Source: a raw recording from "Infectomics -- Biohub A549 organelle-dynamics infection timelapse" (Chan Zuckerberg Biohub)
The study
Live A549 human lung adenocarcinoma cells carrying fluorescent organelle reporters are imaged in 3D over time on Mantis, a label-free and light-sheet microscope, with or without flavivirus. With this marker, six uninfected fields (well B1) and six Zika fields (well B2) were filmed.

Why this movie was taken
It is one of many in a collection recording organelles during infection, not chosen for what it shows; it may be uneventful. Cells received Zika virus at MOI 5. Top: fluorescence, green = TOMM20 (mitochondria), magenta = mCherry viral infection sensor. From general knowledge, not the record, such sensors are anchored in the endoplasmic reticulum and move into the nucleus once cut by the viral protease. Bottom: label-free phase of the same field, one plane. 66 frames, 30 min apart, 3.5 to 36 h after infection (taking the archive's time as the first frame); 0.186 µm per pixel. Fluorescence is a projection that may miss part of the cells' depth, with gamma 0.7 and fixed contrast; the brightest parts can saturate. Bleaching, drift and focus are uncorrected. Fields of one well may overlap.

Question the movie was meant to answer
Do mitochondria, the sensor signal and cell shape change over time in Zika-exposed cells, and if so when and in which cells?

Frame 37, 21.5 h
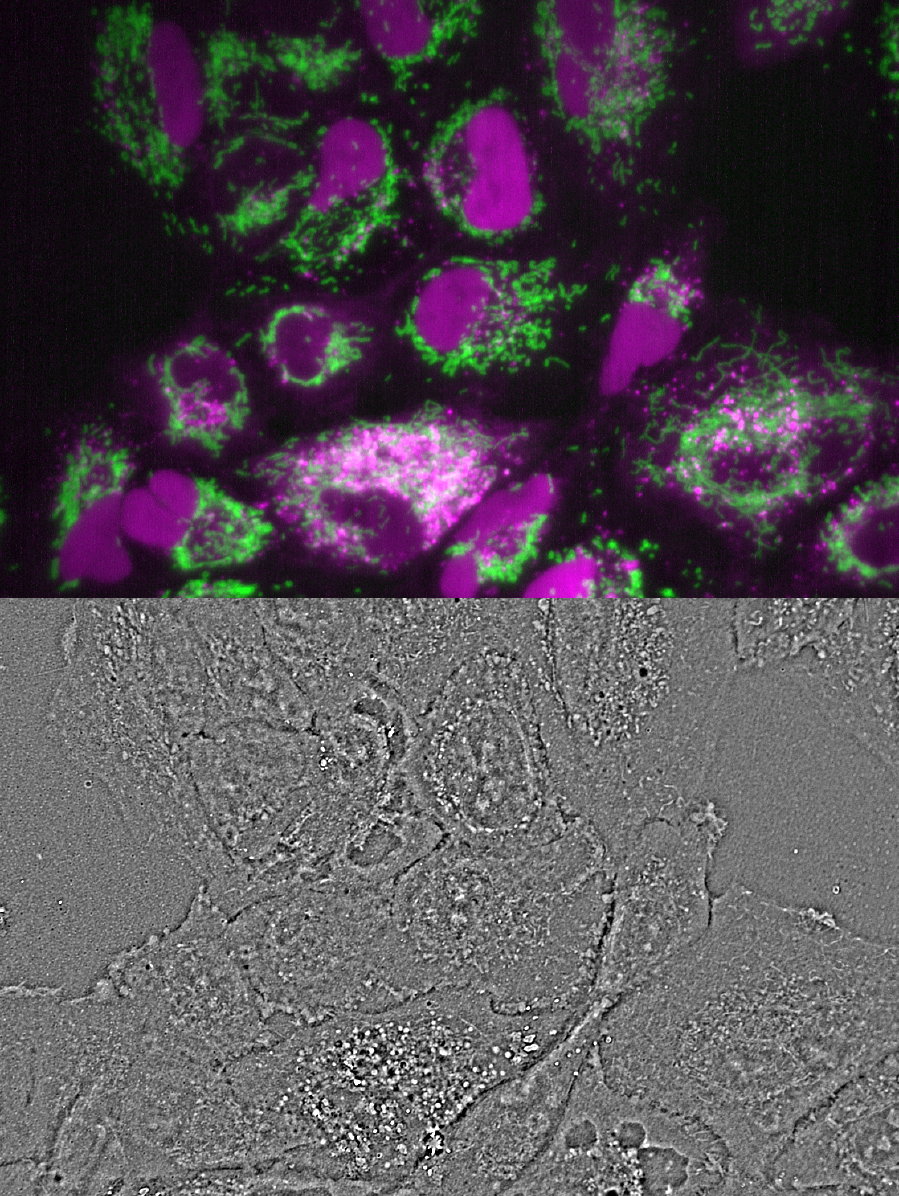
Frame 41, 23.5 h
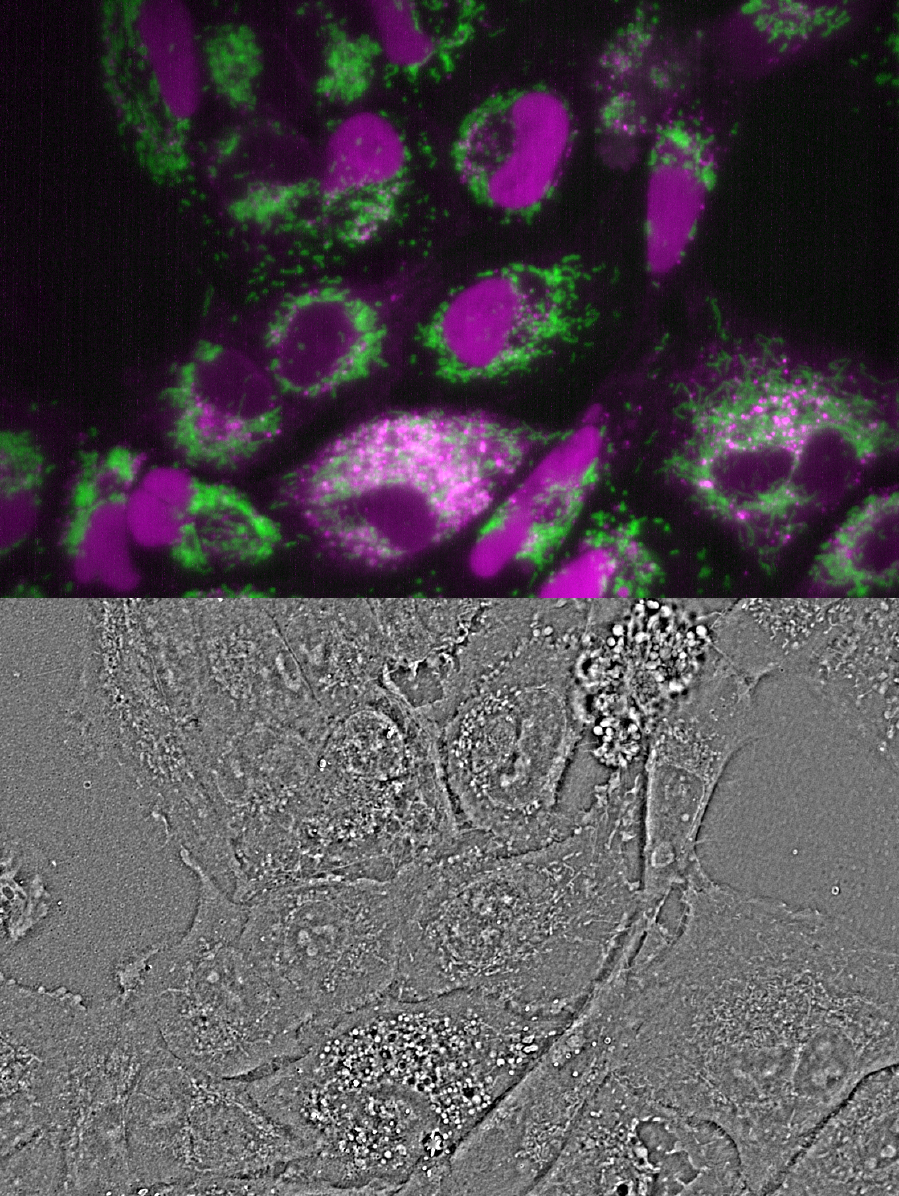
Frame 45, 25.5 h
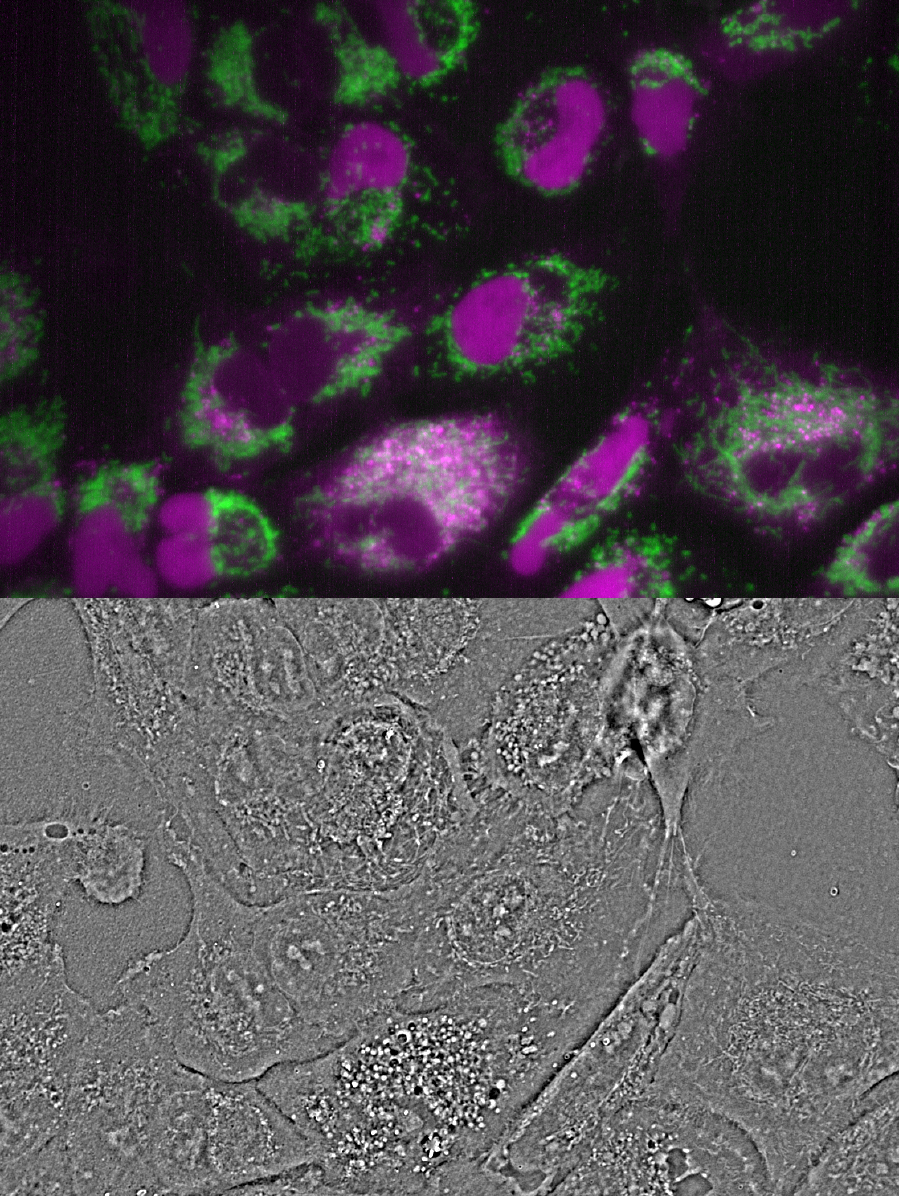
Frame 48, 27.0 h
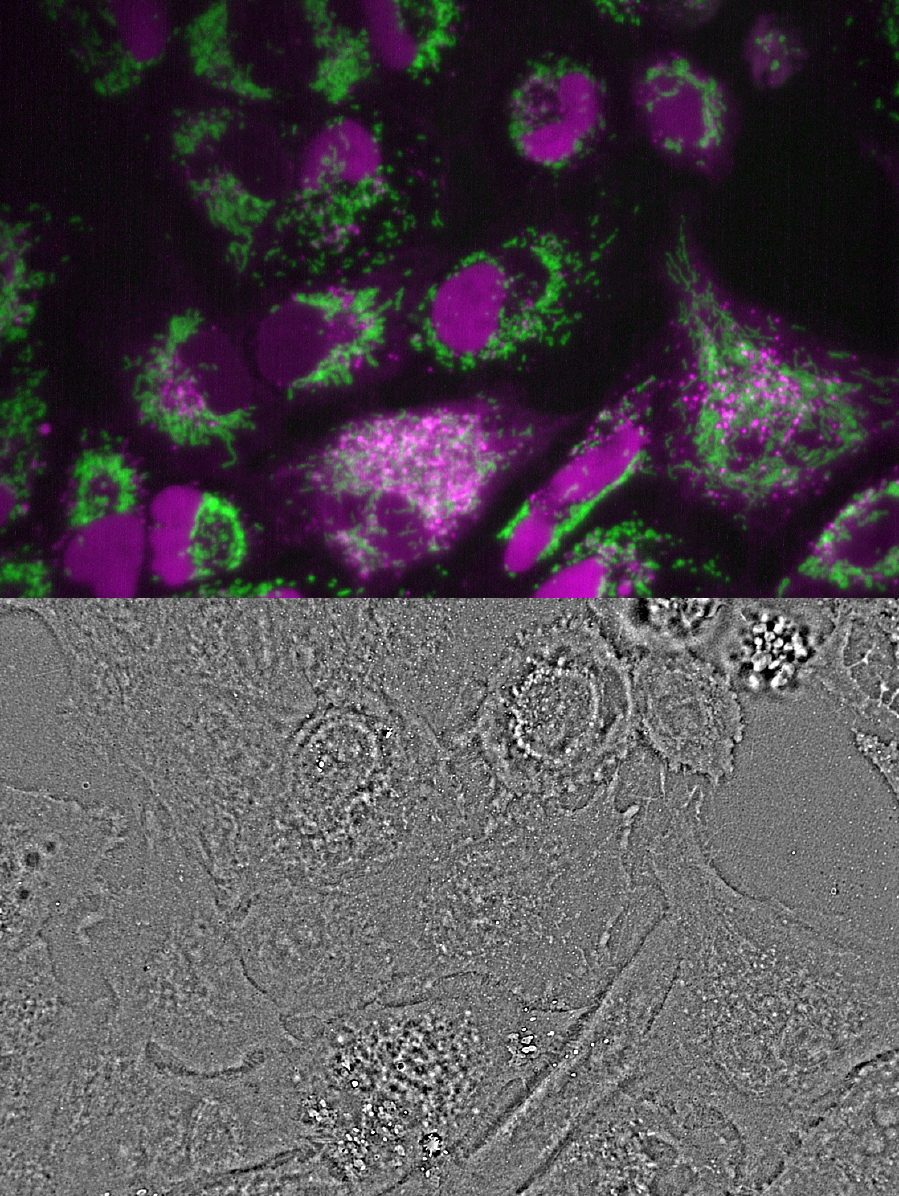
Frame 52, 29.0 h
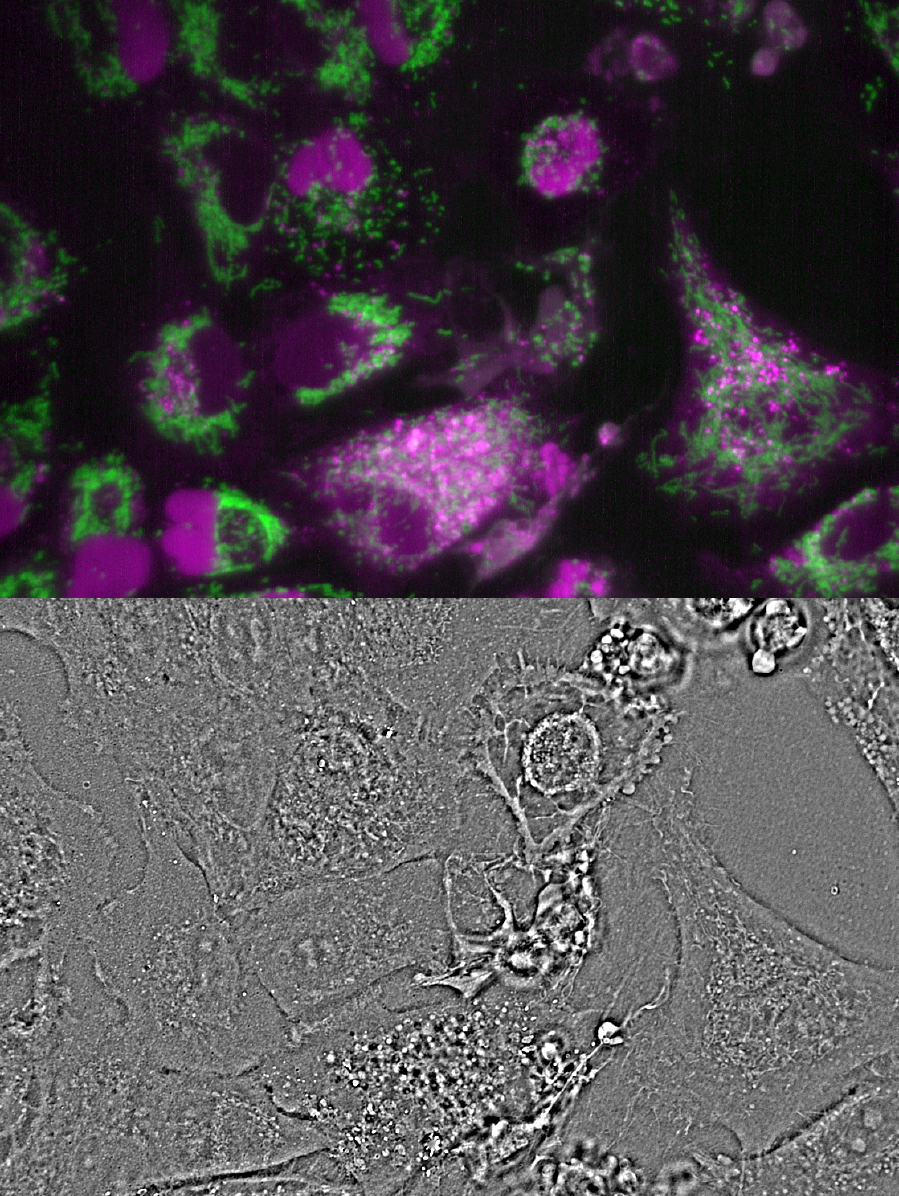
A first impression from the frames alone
A smooth clear compartment grows beside the nucleus for hours, then the cell collapses within half an hour. From 23.5 h the cell opens a smooth clearing that excludes mitochondria and mCherry puncta. It grows to about 40 µm² by 26.5 h under an arch of TOMM20, and the cell collapses by 27.5 h. No comparably sharp vacuole edge is obvious in the single-plane phase, so a cytoplasm-like replication region and a fluid-filled vacuole both remain open. Zika is known from other work to gather replication membranes beside the nucleus and, in some cells, to cause ER-derived vacuolisation with paraptosis-like death. Steady growth ending in death could be a visible countdown, and it differs from the stable mitochondrial rings of other bright cells.

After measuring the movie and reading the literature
Infected cells clear organelles beside the nucleus
In one Zika-exposed cell a mitochondria-free patch beside the nucleus grew for about three hours before the cell died, but four of nine cells with such patches were still alive at the end and two cells died without one, so the patch is not a dependable death timer.

A flavivirus rebuilds the endoplasmic reticulum beside the nucleus of its host cell. Is a clear pocket in one Zika-exposed A549 cell such a zone or a vacuole, and does its growth foretell death?

The deciding tests are missing. Nothing here marks ER, viral RNA or protease, so the pocket's contents are untested. An automatic hole count did not separate Zika from uninfected fields; most control hits were nuclei or gaps between cells, so absence in controls rests on the eye.

The observation itself holds, in one cell. A gap among the mitochondria appears at frames 39-41 and rounds into a smooth clearing under an arch of TOMM20. Its area rises from about 10 µm² at frame 41 to 20 at 44, 42 at 47 and 52 at 48; the value depends on threshold, the growth does not. By frame 49 the cell has collapsed. Projection may hide material above or below, but it is unlikely to invent a gap tracked through eight frames.

The contents look more like cytoplasm than fluid. Mitochondria are excluded almost to the nuclear level, yet diffuse mCherry is not lower than in cytoplasm equally far from the nucleus, and phase shows no rim at frames 42-46. Nuclear blur adds red, and the phase plane has dropped by frames 47-48. A vacuole is disfavoured, not excluded.

The countdown is not dependable. I followed nine cells with such zones in four Zika movies, not blind and from one well. Five died or probably died, and four were alive at the last frame: one with a zone for 18 h, two others in that field, and one in the main movie with a smooth round pocket for 5 h. Two more bright cells died without a comparable pocket. Because five of nine died, an association with death remains possible; I did not compare death rates. One death, at a frame edge, I had first misread as survival, and its pocket had shrunk beforehand.

The best explanation is a virus-built organelle-exclusion zone in a dying infected cell. Fine-grained phase texture in the 18 h example supports it, but it is inference. The nearest paper opened describes a toroidal Zika compartment beside the nucleus. Others describe ER-derived vacuoles before paraptosis-like death (review) and death of more than half of reporter-positive A549 cells within 16 h of translocation; the focal cell's 9.5 h is unremarkable. No paper accompanies the record. What remains new is a time course of mitochondrial exclusion in one living cell.

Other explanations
1. Fluid-filled ER-derived vacuole (paraptosis-like). For: round smooth outline, late growth, death. Against: no phase rim at frames 42-46; diffuse mCherry not lower than cytoplasm at the same distance from the nucleus; one pocket, not massive vacuolisation. Not excluded: phase is out of plane at frames 47-48 and nuclear blur adds red. About 20%.
2. Ordinary or pre-death rearrangement of mitochondria, or a Golgi/centrosome zone, not specific to virus. For: the automatic hole count did not separate controls. About 18%. 
3. Unlabelled nuclear lobe or micronucleus. This gives a look-alike hole in uninfected B_1_001001 that joins the nucleus (frames 50-66). Against here: nucleus about 123 grey levels, pocket 37-40. About 4%.
4. Lipid droplet or overlying body. Against: no high-contrast phase body. About 3%.
5. Focus or projection artefact. Against: mitochondria sharp, followed over 8 frames, begins before the phase focus drop. Very unlikely.

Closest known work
Nearest opened: PMC13517270 (passages): Zika reorganises the ER into a toroidal replication compartment adjacent to the nucleus in SNB-19 and HEK293T cells. Same: position beside the nucleus. Differs: other cells; the passages read do not deal with mitochondria, live growth or time to death. 
PMC5850402 (opened, passages): A549 cells with a Zika protease reporter filmed live; more than half died within 16 h of nuclear translocation. Same: cell line, type of readout, infected cells die; the focal cell's about 9.5 h fits. Differs: the passages read describe no organelle pocket. 
PMC6971992 (opened, review): summarises Monel et al. 2017 (ER-derived vacuoles then paraptosis-like death, by time-lapse and EM) and cites Cortese et al. 2017 on replication factories; neither original was opened. Same: vacuole then death. Differs: extensive vacuoles, not one pocket. 
Abstracts only: PMC7708840 (dense central ER matrices); PMC8435300 (viral factories by electron tomography); PMC9640912 (live dual dengue/ER reporter).
Left as new: only a live time course of TOMM20 exclusion in one dying cell.

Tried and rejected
Pocket finders of checks picked gaps between neighbouring cells in early frames and were not used there. The ray-enclosure tracker follows the focal growth at frames 40-48 but is noisy before frame 40, and reports 1-2.9 µm gaps in cells with scattered mitochondria and no pocket (for example the cell dying at frame 60), so radius alone does not define a pocket. 
The automatic control comparison went against specificity: small enclosed holes at frames 40/48/62 were 36/33/54 and 9/28/10 in two uninfected fields, 20/27/20, 71/54/44, 26/14/31 and 41/35/24 in four Zika fields. The same call's bright-object count was 7-9 in controls and 6-15 in Zika fields, so the brightness cut is not specific to infection either. 
I first read the B_2_000000 cell as a survivor; checks show probable collapse at frames 64-66, so it is now counted as a death. A hole in an uninfected cell was rejected as a nuclear lobe.

